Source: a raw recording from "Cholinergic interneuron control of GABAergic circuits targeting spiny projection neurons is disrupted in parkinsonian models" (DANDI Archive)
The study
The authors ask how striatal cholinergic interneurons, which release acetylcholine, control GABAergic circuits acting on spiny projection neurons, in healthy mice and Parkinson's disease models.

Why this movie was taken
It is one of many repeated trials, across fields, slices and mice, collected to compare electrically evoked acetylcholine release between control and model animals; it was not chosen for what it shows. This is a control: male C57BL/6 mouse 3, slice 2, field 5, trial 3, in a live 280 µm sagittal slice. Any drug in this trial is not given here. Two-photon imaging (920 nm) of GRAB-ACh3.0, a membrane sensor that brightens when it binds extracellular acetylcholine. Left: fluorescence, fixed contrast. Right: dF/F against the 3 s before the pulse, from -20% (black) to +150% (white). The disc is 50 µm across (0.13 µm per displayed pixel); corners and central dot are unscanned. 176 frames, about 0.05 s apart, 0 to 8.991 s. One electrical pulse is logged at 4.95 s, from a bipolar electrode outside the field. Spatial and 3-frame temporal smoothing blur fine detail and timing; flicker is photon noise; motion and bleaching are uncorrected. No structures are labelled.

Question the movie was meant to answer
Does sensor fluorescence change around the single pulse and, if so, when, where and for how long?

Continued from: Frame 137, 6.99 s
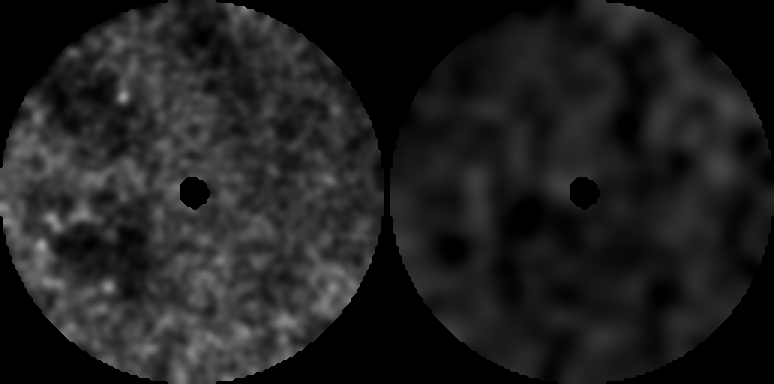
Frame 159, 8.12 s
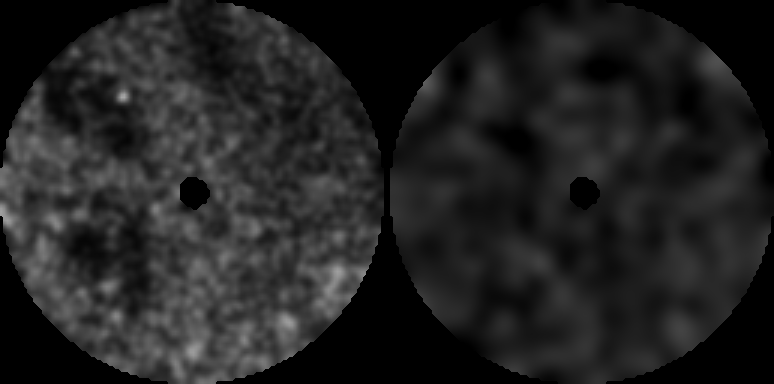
The cholinergic network stays at rest for another 1.1 s, now about 3.2 s after the pulse, with average dF/F still close to zero. The interneurons therefore show neither a delayed shared release nor a field-wide drop in acetylcholine. If they paused or rebounded after the pulse, the change in tone was too small or too brief for this trial to resolve. Clearance has not been followed by a lasting shift in tone, and the axons have probably resumed unsynchronised firing, although their vesicle stores may not yet have refilled; only a second pulse would test that.

Patches of both signs mostly move between moments. One at the field edge is raised at both 7.91 and 8.12 s, longer than smoothing alone should carry, but it is weak and at a dim margin, so noise remains likelier than local release. The probable cell bodies and the bright spot hold position; the points bordering the pair fade at 8.12 s, as they have before.

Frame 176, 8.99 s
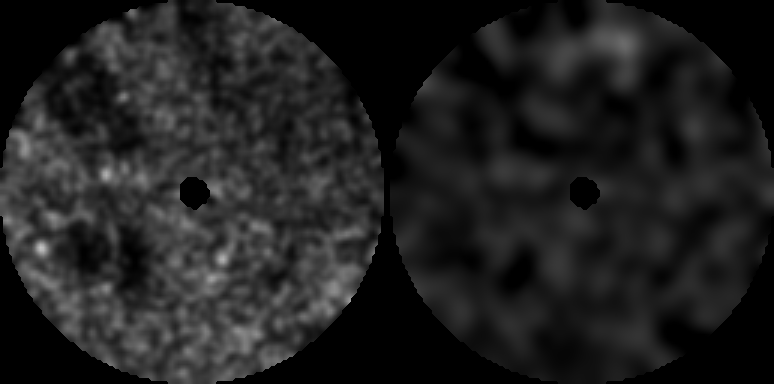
The cholinergic network ends the trial at rest, with average dF/F within about 2% of the baseline some 4 s after the pulse and no sign of a late shared release or lasting loss of tone. At 8.99 s a patch over one of the dim areas at the field margin, probably a cell body or fibre bundle, reaches roughly 40 to 50%, among unusually strong patches of both signs. It was absent at 8.84 s and appears only over the last two frames, which share smoothing; the final frame also has fewer neighbours and this area little light, so noise is likelier than local release. The bright spot by the edge cell body dims while points near the pair sharpen, perhaps through noise or slight focus change.

Over the whole trial, one pulse evoked a single, nearly synchronous acetylcholine transient across the neuropil, weakest over the probable cell bodies, that was almost gone within about 0.9 s. Acetylcholinesterase probably ended it, but sensor unbinding also shapes the decay, and without a blocker this trial cannot separate them.

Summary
In striatum, cholinergic interneurons spread acetylcholine from dense axon arbors onto spiny projection neurons and other axons, and acetylcholinesterase limits how long it acts. From 0 to 4.83 s, GRAB-ACh3.0 showed no release above noise, only a slow decline of a few percent that fits bleaching, although asynchronous firing could sustain a steady tone hidden in the baseline. Around the pulse at 4.95 s, axons probably depolarised together and released acetylcholine from many varicosities. The sensor rose across the neuropil, appearing from 4.88 s only because of temporal smoothing, and plateaued at about 70 to 100% dF/F by 4.98 to 5.03 s. Probable cell bodies rose only about 45%, and the map's damping of dim areas makes them look weaker still. The centre's early lead recurs at the same moment in other control fields, so it fits scan order better than spreading transmitter. The signal then fell everywhere, roughly halving every 0.15 to 0.2 s, to about 17% at 5.39 s and near baseline by 5.86 s. Acetylcholinesterase probably removed most free transmitter, while sensor unbinding also shaped the decay. From about 6.06 to 8.99 s the network stayed at rest, with no resolved second release or dip.

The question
Yes: fluorescence rises once, around the single pulse. The movie answers "whether" clearly, and "when", "where" and "how long" partly. The rise spans 4.88 to 4.98 s and is near its peak at 5.03 s, but smoothing and scan timing hide the true onset and rise speed. It covers nearly all the neuropil, strongest between the edge cell body and the pair and weakest over the probable cell bodies; release sites are not resolved. It halves within about 0.2 s of the plateau (5.19 s) and is near baseline by 5.86 s, though a weak tail could hide in noise. One control trial cannot show a disease difference or prove which axons released the transmitter; among other control fields, decay was as fast in one and more than twice as slow in another.

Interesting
1. Neuropil between the edge cell body and the pair averaged about 105% against 80% elsewhere, with peaks near 140%, and kept some lead until about 5.34 s. Dense varicosities, weaker enzyme activity or more responsive sensor could explain it. I am fairly sure of the difference, unsure of its cause. Averaging trials, applying saturating acetylcholine, then staining for the vesicular acetylcholine transporter and acetylcholinesterase would help.

2. Decay looked close to a single exponential, with a half-life of about 0.18 s, faster than sensor unbinding reported in cultured cells. In other striatal slices, inhibiting acetylcholinesterase prolongs this sensor's single-pulse response (PMC13449880), so rapid clearance probably contributes; incomplete binding and temperature could too. I am fairly sure of the fast fall, less of its cause. Unsmoothed traces, brief acetylcholine puffs and an acetylcholinesterase blocker would test this.

3. No distinct field-wide dip or rebound followed; the average settled 1 to 2% below baseline without recovering, which fits bleaching. Single interneuron spikes can pause neighbouring interneurons in slices (PMC7547109), but a brief pause would fall under the decaying response, or ambient acetylcholine may be too low for it to show. I have low confidence in either. Cell-attached interneuron recordings during imaging, plus a muscarinic antagonist to reveal sensor-bound tone, would separate them.

